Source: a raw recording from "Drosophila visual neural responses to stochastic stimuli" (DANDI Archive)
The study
The authors manipulate ion channel expression in single cell types of the fly motion-detection circuit and ask how the timing of excitatory and inhibitory inputs bears on the speed tuning of the direction-selective T4 (light edges) and T5 (dark edges) cells.

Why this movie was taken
It is one of many recordings from flies of different genotypes, collected to compare T4/T5 visual responses; it was not chosen for its content. This female is, going by its label (T4T5_GC6f_SloRNAi), a genetic control: slo RNAi transgene with no target cell type. T4 and T5 in the optic lobe of the living fly express GCaMP6f (brighter as calcium rises), imaged by two-photon at 930 nm. Left: fluorescence, fixed contrast. Right: dF/F against each pixel's 25th percentile in this clip, black -37.2%, white +389.7%, dim pixels damped. The clip covers the first 59.69 s of a longer session: 195 frames, each averaging 4 raw frames, about 0.31 s apart (taking 13 Hz as correct; a header says 3 Hz). Visual stimuli were used, but their identity and times in this clip are not stored. Smoothed by 1 px, enlarged 2x; scale unknown; orientation may be rotated or mirrored. Stored frames appear motion-corrected, so black margins and jumps may be artefacts; horizontal stripes or uniform flicker are probably stray stimulus light.

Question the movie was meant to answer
Where and when, if at all, does calcium-dependent fluorescence change in T4 and T5 cells of this control fly during the session?

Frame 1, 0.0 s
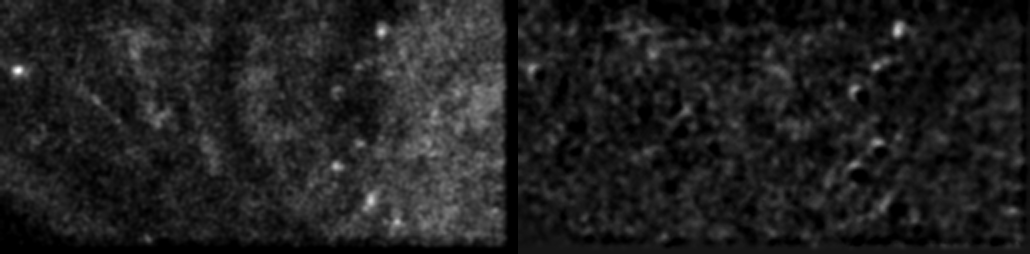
T4 and T5 cells are where the fly's optic lobe first computes motion direction. T4 dendrites in the innermost medulla handle light edges and T5 dendrites in the outer lobula handle dark ones, and both send axons to the lobula plate, where four layers each represent one direction. Each dendrite compares excitatory and inhibitory inputs arriving with different delays from neighbouring points in space, so input timing sets the preferred speed. Slo, a calcium-activated potassium channel, could alter that timing by speeding repolarisation. Here its RNAi transgene has no driver to express it in a target cell type, so Slo should be normal and the recording should show baseline T4/T5 behaviour.

The cells now look close to rest. Low-calcium GCaMP6f is dim, and only faint curved bands of neuropil stand out, probably T4/T5 arbors whose layer I cannot assign. The broad diffuse glow beside them may be other labelled tissue or background. dF/F shows no coherent activation of any band; the weak arc in the close-up is barely above noise. The compact spots carry paired bright and dark rims, which suggests slight tissue displacement rather than calcium entry. Any stimulus response should appear as a rise confined to these bands.

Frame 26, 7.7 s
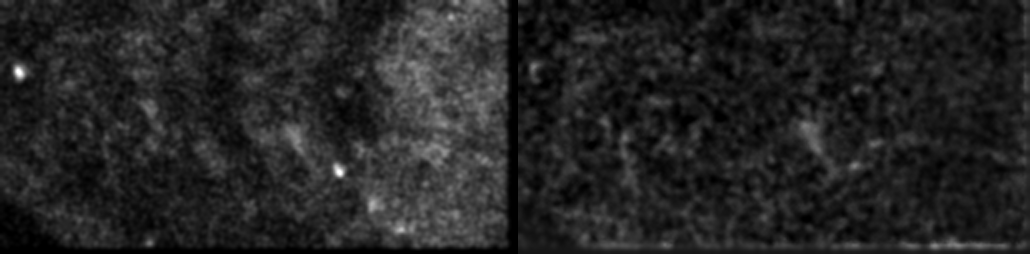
Small groups of T4/T5 processes show local calcium rises, one group at a time, with no whole band responding. The thin straight process beyond the bands brightens first, strongest at 0.6 s and again at 1.2 s, and is near rest by 1.8 s. A clump in the band farthest from the diffuse glow then peaks at 2.5 s, dips, and rises again at 4.6–6.2 s before fading by about 7 s. The tissue shifts in the first second but has settled by 1.2 s. Such rises suit GCaMP6f reporting depolarisation and calcium entry, probably through voltage-gated channels, and the clump's second rise suggests renewed input to the same arbors. T4/T5 arbors are retinotopic, so local stimuli could do this, but spontaneous activity is equally possible.

At 7.7 s an elongated patch brightens in the band beside the diffuse glow, while the earlier clump is dim. The compact spots keep their brightness, so this is probably calcium rather than refocusing. Four curved bands can be told apart at rest, as expected if they are the four lobula plate layers, each receiving T4 and T5 axons of one preferred direction (PMC5582866).

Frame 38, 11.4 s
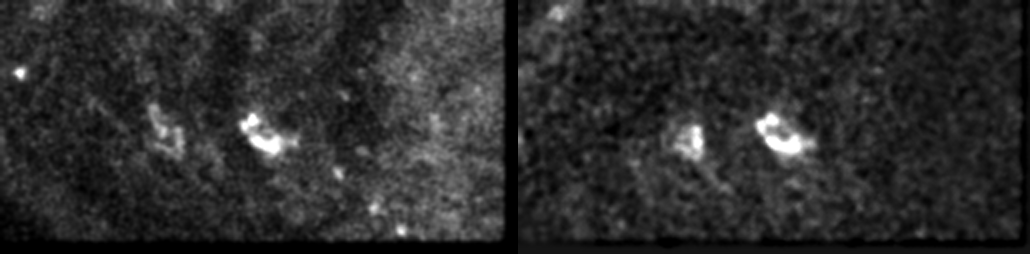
T4/T5 cells now produce the strongest calcium signals so far, in two stages. First the patch beside the diffuse glow strengthens, is joined by 8.6 s by a second site along the same band, and fades by 9.5 s. Tissue in the field corner and fine neurites beyond the bands are active with it, from 8.0 s to about 10 s.

Then a signal enters at the field edge (10.2 s), becomes clumps in two bands (10.8 s), and by 11.4 s is a hollow, intense cluster in the second band from the glow and a weaker one in the fourth, both further along and away from the compact-spot end. The third band, lying between them, hardly responds. Since these arbors are retinotopic, the progression could reflect an edge or object crossing the visual field, activating two layers at matching positions. A faint glow rises over the same seconds even where there is no labelled tissue, probably stray stimulus light. If so, the screen is brightening, which would favour T4, the light-edge detector, though separate cells firing by chance are not excluded. The hollow shape probably outlines the arbors of one or a few cells.

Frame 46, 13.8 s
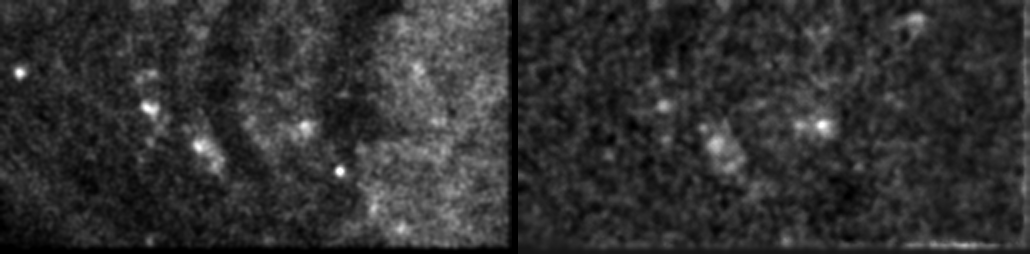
The T4/T5 response travels on while its brightest site lingers. In the second band from the glow, calcium spreads from the hollow cluster to arbors further ahead by 12.0–12.3 s, in the direction it was already moving, and that forward site is fading by 12.9 s. This continued order favours input moving across neighbouring retinotopic positions. The original site shrinks to a V and fades over about two seconds, leaving one spot in dF/F. GCaMP6f usually decays faster than this in fly neurites, so continued input probably kept calcium entering for part of that time.

The partner cluster in the fourth band drops out between 11.4 and 11.7 s, with only a weak trace further ahead by 12.0–12.3 s, so its response is briefer. In the third band, which the sweep had largely skipped, an elongated patch emerges from 12.6 s and is clear by 13.5 s as the V fades. Its different band and later timing suggest other cells, perhaps of another layer and preferred direction, rather than a second compartment of the cells already active.

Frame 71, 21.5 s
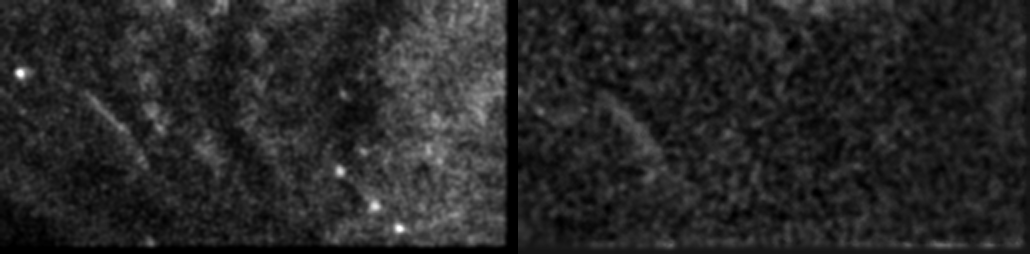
The T4/T5 arbors return to rest within about 1.3 s and stay quiet for four to five seconds. By 15.1 s only weak remnants of the active sites are left in dF/F, and by 16.3 s neither stands out. The compact spots dim at 15.1 s but are fully bright again by 16.3 s while the arbors stay silent, so this fall is probably real calcium clearance, by pumps and exchangers once input stops, rather than a change of focal plane. The clumps still visible in fluorescence are resting GCaMP6f, since they barely register in dF/F. The faint background glow stays raised throughout. If it is stimulus light, the cells ignore steady brightness, as motion detectors should.

From 20.0 s weak patches rise barely above noise. The thin straight process then doubles its brightness at 20.9–21.2 s and is already fading by 21.5 s. Its spots-free path and position match the process active at 0.6–1.2 s, so it is probably the same one. The glow is beginning to fall at about this time.

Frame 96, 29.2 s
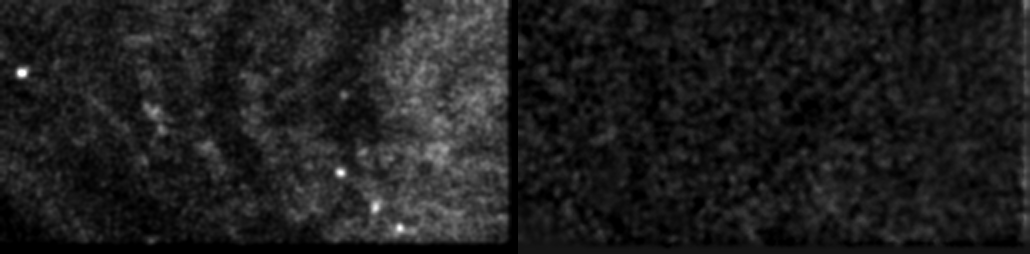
T4/T5 cells produce a second paired sweep, then return to rest. A signal enters at the field edge at 22.2–22.5 s, forms clumps in the second and fourth bands by 22.8 s, and runs on through both until about 24.0 s, away from the compact-spot end as at 10.2–12.3 s. The same two bands in the same order make shared retinotopic input more plausible than chance firing. This time the background glow is falling, so T5 cells, the dark-edge detectors, probably carry the response. T4 and T5 cells with the same preferred direction share a lobula plate layer (PMC5582866), which would explain the matching bands. The second band stays moderately active until about 24.9 s, and one clump in the fourth until about 26 s.

The straight process brightens during the sweep (23.4–23.7 s) and more strongly at 25.8–26.2 s, when the compact spots are steady, so calcium rises in it after the main sweep has passed. At 26.8 s the tissue moves and the spots dim, so the sharp dF/F marks there are less certain. From 27.7 to 29.2 s nothing stands out, which suggests calcium has been cleared.

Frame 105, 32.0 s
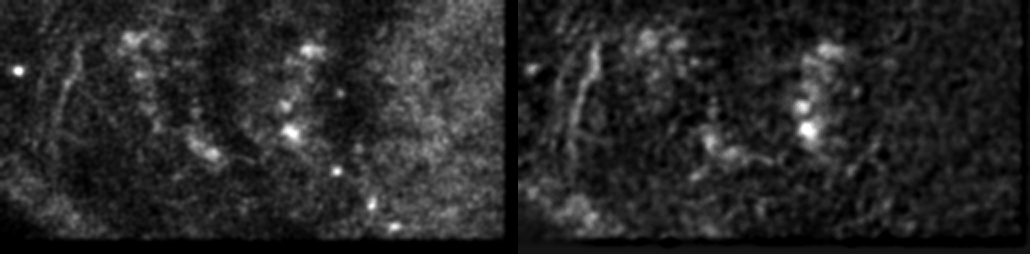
T4/T5 cells now fire their most widespread burst so far, after about three seconds near rest. Apart from a slight rise near the compact spots at 30.5–30.8 s, little happens until 31.4 s, when a weak patch brightens in the band beside the diffuse glow. By 32.0 s that band carries a beaded column of calcium signals, and separate sites are active in the third and fourth bands. Each bead may be the arbor of one or a few cells. Recruitment of so many retinotopic sites within about 0.6 s suggests an extended stimulus or rapidly moving edge better than a small object, though shared spontaneous drive remains possible.

The corner tissue and the long curved neurites beyond the bands also brighten, as they did with this band's activity at 8–10 s. On both occasions the background glow is rising, so these are probably T4 cells answering a brightening. A fine neurite runs from the third band's clump toward the brightest bead, but a connection is not resolved. The compact spots shift slightly but stay sharp, so movement may contribute to the thin lines, but hardly explains the broad clumps. The diffuse region stays silent in dF/F.

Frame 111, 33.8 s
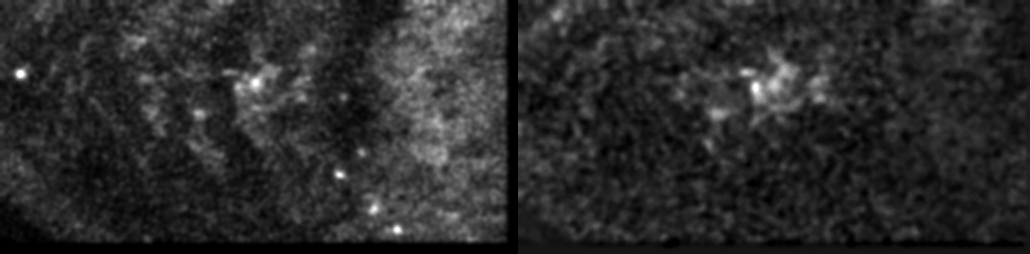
The T4/T5 burst peaks, shifts and ends, and activity then appears in a different band. The column beside the diffuse glow fills in between its beads by 32.6 s. At 32.9 s the end farther from the compact spots is still intense, while the end that was brightest at 32.0 s has faded. A clump at the far end of the fourth band strengthens over the same interval as one in the third weakens, but these lie in different bands, so they need not be one moving signal. The column's own shift fits retinotopic input moving along it, perhaps an edge, though spontaneous drive is not excluded.

Most of the signal falls by 33.5 s, as input stops and calcium is cleared. The compact spots look weaker then, so a focus shift may exaggerate the last step. By 33.8 s a branched cluster lights up in the second band, which was nearly silent during the burst. These may be cells of another lobula plate layer, preferring a different direction.

The diffuse region shows only a weak dF/F streak at 32.6–32.9 s.

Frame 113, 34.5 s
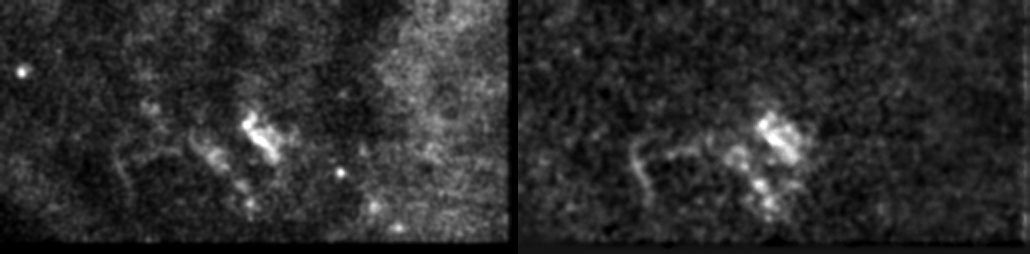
T4/T5 cells turn the branched cluster of 33.8 s into another travelling response, running the opposite way to those of 10–12 and 22–24 s. By 34.2 s calcium has fallen in its first branches and risen just further along the second band as a crescent of lobes, nearer the compact-spot end. By 34.5 s this has narrowed to an intense bar. The third band follows in the same direction, with weak patches giving way to a beaded row, while the fourth band, the partner in both earlier sweeps, responds weakly. The compact spots barely move, so new arbors are being recruited as others clear calcium. This swap of partner is what direction-selective layers should show: known layers come in oppositely tuned pairs (PMC5582866), and the third and fourth bands behave like one. The second band is active both ways, so it may mix cells of different tuning.

A fine neurite leading away from the third band lights up at 34.2 s. By 34.5 s its near limb dims while the limb beyond the bend strengthens. Depolarisation should spread along one neurite faster than this, so the two limbs may belong to different cells.

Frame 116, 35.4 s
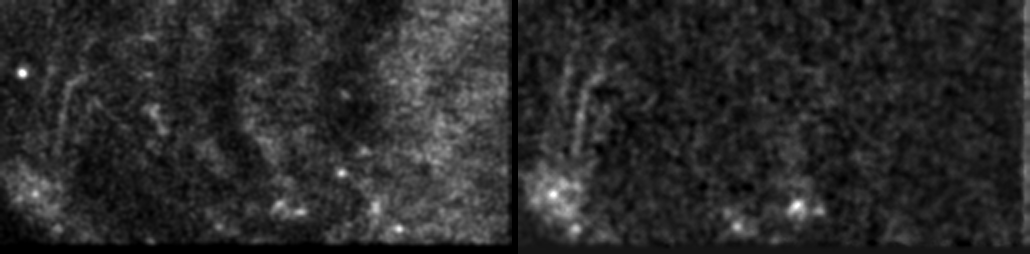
The paired sweep runs on to the compact-spot ends of the second and third bands and dies out there, while calcium rises again in the corner tissue. At 34.8 s the intense bar is fading as a ring of lobes lights up beyond it, next to a very bright spot at the third band's far end. By 35.1 s one clump dominates. By 35.4 s it has shrunk, with small sites further along toward the edge. Each site lasts only one or two frames, as expected if input moves from one retinotopic position to the next.

The corner tissue, partly cleared since the burst of 32.0–33.2 s, rises again from 35.1 s and is strong by 35.4 s, when two roughly parallel neurites, one running toward it, also brighten. The compact spots barely move, so refocusing is unlikely. These neurites lie beyond the bent one active at 34.5 s, which supports successive cells rather than slow spread along one. The corner has been active only while the background glow rises, so it may hold T4 dendrites, whose axons turn back from the medulla to the lobula plate (PMC6797552), but a link to the bands is not visible.

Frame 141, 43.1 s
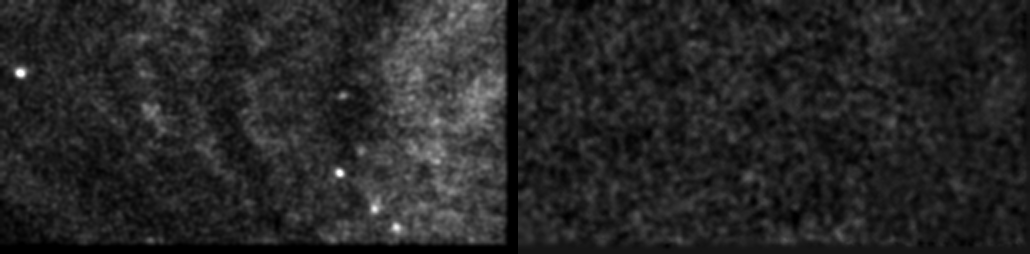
T4/T5 cells end this run of activity with signals at new sites, then return to rest. The corner tissue peaks at 35.7–36.0 s with its neurites, then declines to baseline by 37.8 s. At 36.3 s an intense cluster appears at the field edge, opposite the ends where the sweep died out, stays strong until about 38.2 s and is gone by 39.1 s. By 37.2–37.8 s moderate clumps form an arc across the bands. The cluster's similar shape throughout suggests sustained or repeated input to the same cells, unlike the brief sites of the sweep. The arc could mark a shared retinotopic position, but adjacent cells active by chance could look similar.

Nothing stands out in dF/F from 39.1 to 43.1 s, while the bands keep their faint resting fluorescence and the compact spots hold position. Calcium has therefore probably been cleared rather than lost from focus. The background glow stays raised through this pause, so if it is stimulus light the cells are again silent under steady brightness and respond only around its changes, as motion detectors should.

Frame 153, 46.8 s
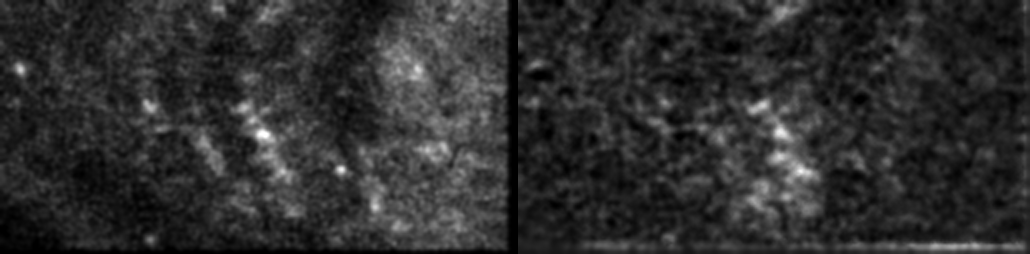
T4/T5 cells end their pause with another travelling response, strongest in the second band from the glow. Its arbors rise barely above noise at 44.3–44.9 s, and at 45.2–45.5 s calcium fills a branched cluster, probably one or a few arbors. By 46.2 s activity has shifted along the band to a broader cluster. At 46.5 s a bright clump is active beside it in the third band, and by 46.8 s the second band carries a beaded column further on toward the compact-spot end. Earlier sites fade as new ones light up, as expected if retinotopic input passes between neighbouring cells. Direction and bands match the sweep of 33.8–35.4 s, and the fourth band is again weak, which supports opposite tuning of the third and fourth bands. The background glow is starting to fall, so T5 cells probably carry this one.

The thin straight process brightens on and off from 44.0 to 46.5 s and is lost at 46.8 s. One compact spot halves at 46.2 s and the tissue shifts at 46.8 s, so movement may contribute to the flicker and to the column's exact shape. The cluster at 45.5 s, when the spots were stable, is safer evidence of calcium entry.

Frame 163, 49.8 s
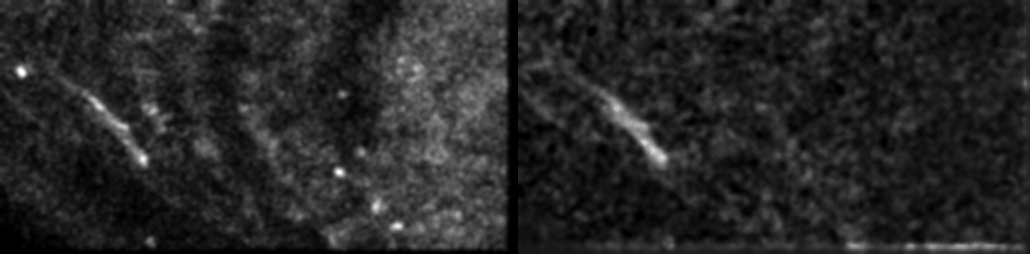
T4/T5 cells finish the sweep at a strong site near the compact spots, then the second band winds down slowly. From 47.1 to 47.7 s calcium is highest in a ring of lobes and an intense clump at that end. Arbors further back have dropped from their 46.5 s peak but do not clear: they hold a moderate level until about 49.2 s, then fall, and by 49.8 s the band is near rest. Residual calcium alone would keep decaying over those two seconds, so continued or broader input is more likely, and a single object passing once is too simple an account. The third band responds only briefly at the compact-spot end.

A fine neurite at the field edge brightens at 47.4–47.7 s and fades. The thin straight process, active earlier at 25.8–26.2 and 44–46.5 s, follows, strong at 49.2 s and stronger at 49.8 s. Some spots dim at 49.2 s but all are sharp at 49.8 s, favouring calcium entry. It has been active only while the background glow is low or falling, so it may belong to T5 cells. Its broad dF/F signal could be several bundled neurites; their parent arbors are not identifiable.

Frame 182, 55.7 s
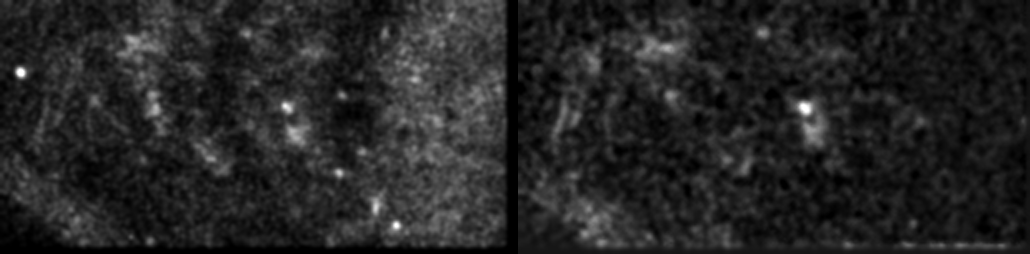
The straight process beyond the bands stays active while the bands rest, then clears, and a new distributed response begins. The process is brightest at 50.2 s and still nearly as bright at 51.1 s, apart from dips when the tissue moves, then falls to baseline by 52.0 s. Its long signal is therefore sustained input followed by a fall within about a second, not slow extrusion. It ends as the background glow reaches its lowest level, as expected if the process carries a T5 response to a dimming screen.

From 52.3 to 55.1 s dF/F is almost flat while resting fluorescence still outlines the bands. At 55.4–55.7 s calcium rises in a spot and adjoining clump in the band beside the diffuse glow, with weaker patches along the fourth band. The corner tissue and parallel curved neurites are active too, as at 32.0 s, and the glow is again rising. That recurrence makes a functional link between them more plausible, probably in T4 cells, though no continuity is visible yet. The compact spots stay sharp, so refocusing is unlikely. Activity at such scattered sites suggests a broad stimulus or shared drive.

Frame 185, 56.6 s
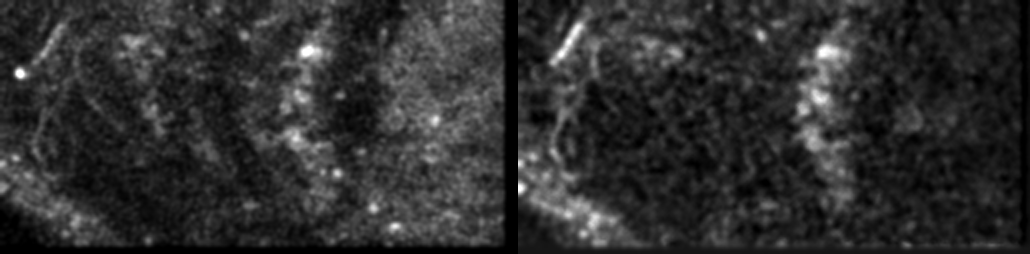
T4/T5 cells now sustain and broaden their response instead of passing it along as a sweep. In the band beside the diffuse glow, the arbors active at 55.7 s stay active while more are recruited on both sides: three clumps by 56.0 s, with the far one strongest by 56.3 s, and a nearly continuous column by 56.6 s. It is the same column that lit at 32.0–32.9 s. Persistence at the first sites suggests prolonged or wide-field input, and its return as the background glow rises again favours a light-driven response over spontaneous drive. The fourth band responds weakly and is fading by 56.6 s.

At 56.0 s curved neurites arch out of the fourth band toward the corner tissue, whose calcium keeps rising. The corner may therefore hold T4 dendrites sending axons to the bands, but individual cells cannot be traced. A different straight strand at the field edge, not the thin process of 49–51 s, brightens from 56.0 s and is intense by 56.6 s. The compact spots change slightly, so refocusing may affect fine neurites, but hardly explains the lasting column.

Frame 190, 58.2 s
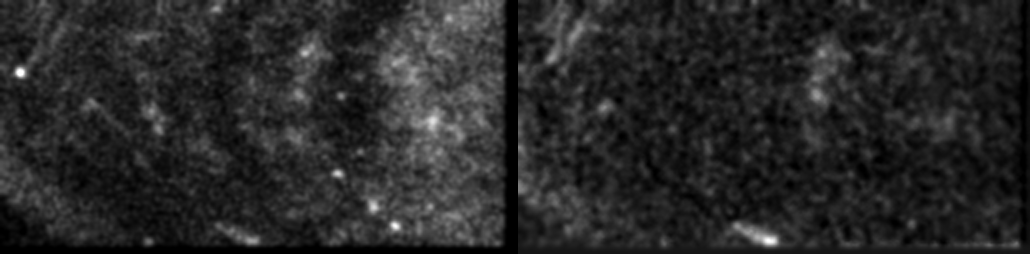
The T4/T5 cells stop their sustained response in stages, and most calcium is cleared within about a second. The column beside the diffuse glow holds through 57.2 s, supporting prolonged input. By 57.5 s its arbors nearest the compact spots have dropped, while two sites further back stay intense, fading to faint remnants by 58.2 s. This staggered loss could mean that input ends earlier at some retinotopic positions, or that the strongest sites simply take longer to clear. Some spots dim at 56.9 s and others recover by 57.5 s, so refocusing is unlikely to explain the whole decline.

The corner tissue peaks at 56.9 s, drops sharply by 57.5 s, ahead of the brightest band sites, but keeps a weak signal to the end of this interval. Its curved neurites have largely faded too. The straight strand at the field edge stays moderately active and resolves into two parallel strands by 57.5 s, as bundled neurites would.

At 58.2 s an elongated patch at the field edge brightens in both views, where the sweep of 10.2 s began, so it is perhaps the start of a new response.

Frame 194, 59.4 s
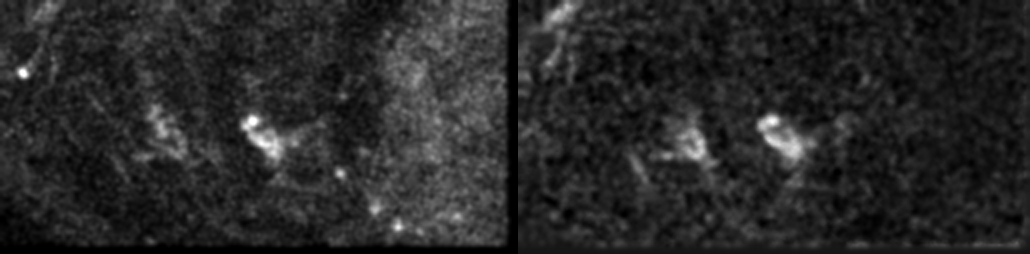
T4/T5 cells launch another paired sweep, and calcium is still high in both bands as the clip nears its end. The edge patch of 58.2 s was the start of this response, since it strengthens at 58.5 s and activity then spreads inward from it. By 58.8 s clumps light up in the fourth band, with weaker patches in the second. Both shift further from the edge by 59.1 s, one as a beaded row, and by 59.4 s each has condensed into a partly hollow cluster, brighter in the second band. Earlier sites clear as new ones rise, while the compact spots move little.

The same arbors fire in the same order as at 10.2–11.4 s, 48.0 s earlier. That precision argues for a repeated visual stimulus rather than chance or spontaneous firing. The sweep runs away from the compact-spot end and uses the fourth band, whereas those of 34–35 and 46–47 s ran toward it and used the third. Each lobula plate layer prefers one direction, so these two bands are probably oppositely tuned layers, while the second takes part both ways. The straight strands beyond the bands dim, then brighten slightly at 59.4 s.

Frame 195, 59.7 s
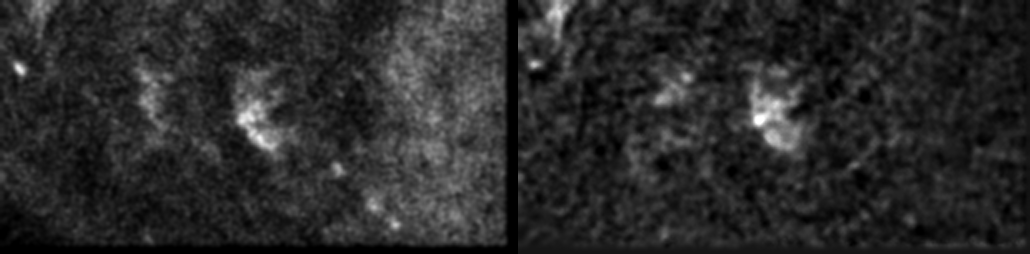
T4/T5 cells carry the paired sweep further from the compact-spot end, and the clip ends with calcium still high in the second band from the glow. The hollow cluster's arbors there stay intense while those just ahead along the band brighten, as they did at 11.7 s. In the fourth band, the lower arbors fall close to baseline in dF/F and a weaker patch further on is active. All the compact spots have shifted together in this same direction, so tissue movement explains part of the apparent advance, but not the newly lit arbors or the fourth band's loss. The overlap between old and new sites probably reflects calcium and GCaMP6f decay outlasting one frame, or input to several retinotopic positions at once. The corner tissue is silent; the lit tissue beyond the bands is a separate strand at the field edge.

Over the minute, this control fly's T4/T5 cells show recurrent, paired, direction-dependent calcium responses separated by quiet periods. Their exact return after 48 s, in step with changes in background light, makes visual drive very likely, although without stimulus identity or speed it does not reveal speed tuning.

